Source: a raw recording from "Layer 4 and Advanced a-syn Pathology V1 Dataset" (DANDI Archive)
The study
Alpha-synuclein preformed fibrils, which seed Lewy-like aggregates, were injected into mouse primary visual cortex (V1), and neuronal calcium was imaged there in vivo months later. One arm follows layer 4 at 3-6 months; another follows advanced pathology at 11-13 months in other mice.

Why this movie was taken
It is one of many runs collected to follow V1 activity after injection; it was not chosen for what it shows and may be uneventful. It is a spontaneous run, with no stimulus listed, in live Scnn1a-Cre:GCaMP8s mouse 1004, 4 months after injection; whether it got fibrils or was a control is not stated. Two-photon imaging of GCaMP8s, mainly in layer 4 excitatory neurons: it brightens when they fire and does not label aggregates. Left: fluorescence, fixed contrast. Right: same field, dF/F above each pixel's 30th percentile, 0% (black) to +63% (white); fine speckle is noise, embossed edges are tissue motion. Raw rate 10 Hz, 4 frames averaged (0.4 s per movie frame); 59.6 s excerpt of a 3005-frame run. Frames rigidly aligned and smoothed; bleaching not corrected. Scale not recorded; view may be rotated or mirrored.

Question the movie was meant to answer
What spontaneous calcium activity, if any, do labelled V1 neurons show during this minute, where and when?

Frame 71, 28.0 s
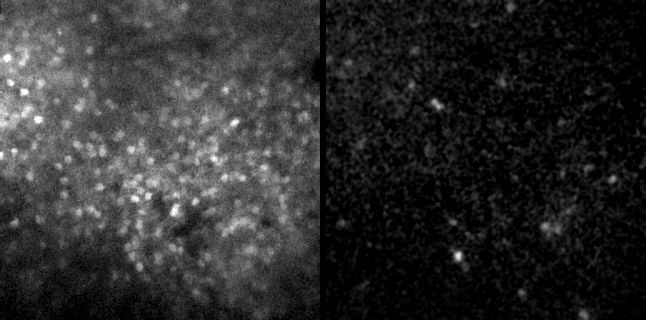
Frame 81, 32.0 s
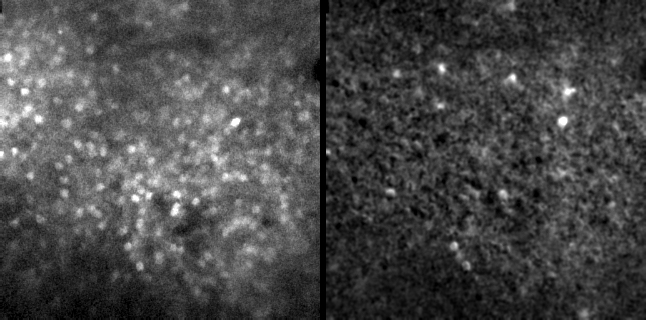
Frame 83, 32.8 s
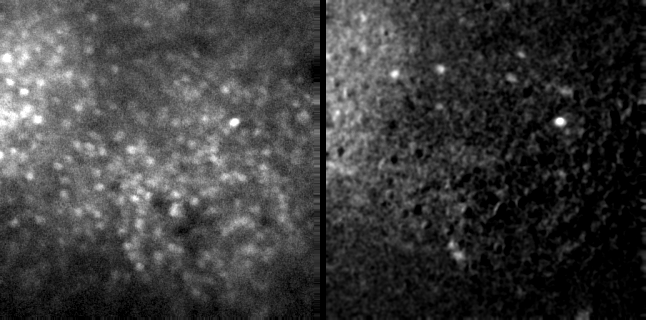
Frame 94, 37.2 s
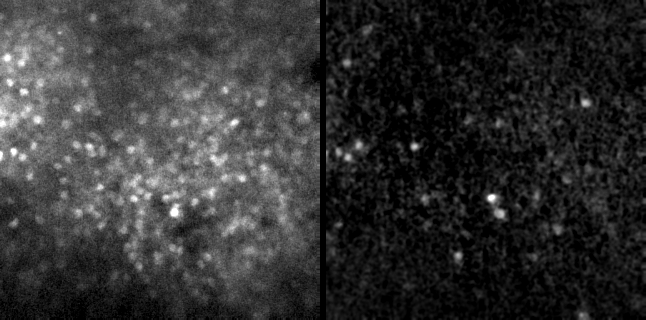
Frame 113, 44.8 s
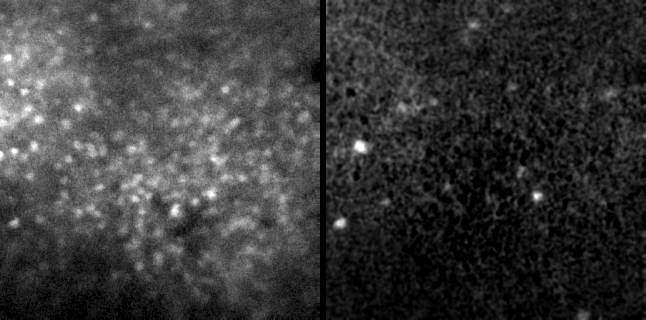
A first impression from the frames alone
Possible partial replay of a multi-cell ensemble, larger than the pair in the summary. At 35.6 s the strong lower-edge cell and the neuron below it are active with weaker neighbours. At 44.0 s the same two are strong again. Two weak spots on the dense-group side reappear at closely matching places, and the between-groups cell that was strong at 35.6 s seems faintly raised. The other lower-edge cell, strong the first time, does not return clearly. Other work shows that cortical subnetworks can recur spontaneously. That this is one such ensemble with changed weights is inference. Both epochs include or adjoin tissue shifts, so the same shift could expose the same weak cells.

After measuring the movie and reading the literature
A few cortical neurons fire together again
In one minute of mouse visual cortex activity with no stimulus listed, four neurons brightened together, quietened, and about nine seconds later brightened together again, while 18 other cells active in the first bout did not return.

The test that would settle this, every event in the 3005-frame run set against behaviour, cannot be run here. What one minute shows is narrower than the reader's title: 4 of the 22 cells that rose in the first bout rose again in the second, and 18 did not.

Those four are the strong cell at the lower edge of the bright group (A), the neuron below it (D) and two weaker cells toward the dense group (E, F). They rise at about 34 s, fall by 40 s and rise again at about 43 s, with centres matching to a pixel. The other lower-edge cell (B) stays near baseline the second time and the between-groups cell (C) barely rises. A, D and E rise once more at about 48 s.

The four are tightly coupled. E and F correlate with A at 0.86 and 0.85, D at 0.79, and within the later bout alone the values are 0.81 to 0.93. When D fires without A, E and F stay quiet. Because the cells were noticed for repeating, I ran a blind search over all window pairs and 124 active cells. It selected this pair of bouts, with four cells; shifted data averaged 2.39 (p=0.026). This is moderate evidence: neighbouring windows give 0 to 3 cells, one control window also showed enriched overlap (p=0.014), two other cells have equally large partner groups, and the population as a whole does not recur significantly.

Tissue motion was the obvious worry, since the first bout contains the worst-registered frames. The weak cells are flat in deformed frames outside the bouts, and the coupling survives dropping bad frames and regressing motion and neuropil. Spots 11 pixels beside the cells show nothing. Averaging and alignment could not link cells this far apart, and unsubtracted traces show the same coupling. Purely axial movement is not fully excluded.

The cause is untested. Surrogates that shift each cell alone cannot tell a wired ensemble from a shared drive. Movement-like deformation accompanies both bouts, so arousal or movement, or an unrecorded visual change, is at least as likely (inference); the record has no behaviour. Firing order is not conserved, so "replay" in the sequence sense is not supported.

Recurring spontaneous ensembles are well described in layer 2/3 of mouse visual cortex (PMC8376248). What remains is one further example, in a movie targeted mainly to layer 4. The mouse's treatment is unknown, so nothing can be said about synuclein. The source paper was not found.

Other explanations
1. Shared arousal, movement, or unrecorded visual/eye drive to a subset of cells: about 0.5, untested, the main live rival. For: image deformation and global brightening accompany the bouts. Against a simple version: frame 43 has both and lifts D but not A, E, F. No running, pupil or eye data in the record.
2. Coincidence of slow transients: about 0.12. For: only two bouts, one control window p=0.014. Against: p=0.026 in the search-corrected test.
3. Tissue shift exposing the same cells: about 0.04. For: first bout has the worst registration (0.938-0.963); F's r with registration quality is -0.53. Against: E, F average 0.02 in six poorly registered frames outside the bouts; r is 0.76-0.84 for D, E, F with bad frames dropped. Purely axial movement is not fully excluded.
4. Neuropil or scattered light: about 0.04. Against: sham spots show nothing; D's solo frames leave E/F at 0.04. Caveat: E and F are 14 px apart and may not be fully independent.
5. Ordered replay: not supported. D leads A in bout 1 (85.5 vs 86.2) and follows in bout 2 (109.1 vs 108.9); J is late in one and early in the other.
6. Processing: not a sufficient cause. Rigid alignment, 0.5 px smoothing and 4-frame averaging cannot link cells 46 px or more apart (inference); the effect is in the left fluorescence panel, so the right panel's 30th-percentile baseline did not make it, and it is present without neuropil subtraction (E 0.89, F 0.90). Averaging to 0.4 s blurs firing order, and the 59.6 s excerpt limits the number of bouts, so recurrence over the run is unknown.

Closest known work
PMC8376248 (opened, passages), nearest: spontaneous ensembles in awake mouse visual cortex, found with circular-shift coactivity surrogates, some stable and some transient, with locomotion-related cells. Same: recurring spontaneous groups, similar null. Differs: layer 2/3, GCaMP6, 5-minute sessions over weeks, no synuclein. What is left as new is only one example in a movie targeted mainly to layer 4 in a fibril study.
PMC8643497 (opened, passages): striatal fibril seeding raises layer 2/3 somatosensory correlations during whisking but not in stationary epochs. Same: in vivo imaging in a synuclein fibril study. Differs: area, layer, seeding site, group comparison; no recurring group in the passages read.
PMC6737089 (not opened): layer 4 and 2/3 avalanches in auditory cortex, per its abstract.
PMC9197391 (not opened): ensemble formation in visual cortex slices.

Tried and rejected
Matching the field to four other movies: no credible match. Whole-population template replay: not significant over the clip. Consistent order: absent. Motion: fails in deformed frames outside the bouts and after regression. Sham spots and unsubtracted traces: no sign of leakage or of a subtraction artefact. Not possible here: the 3005-frame test and any behavioural regression.

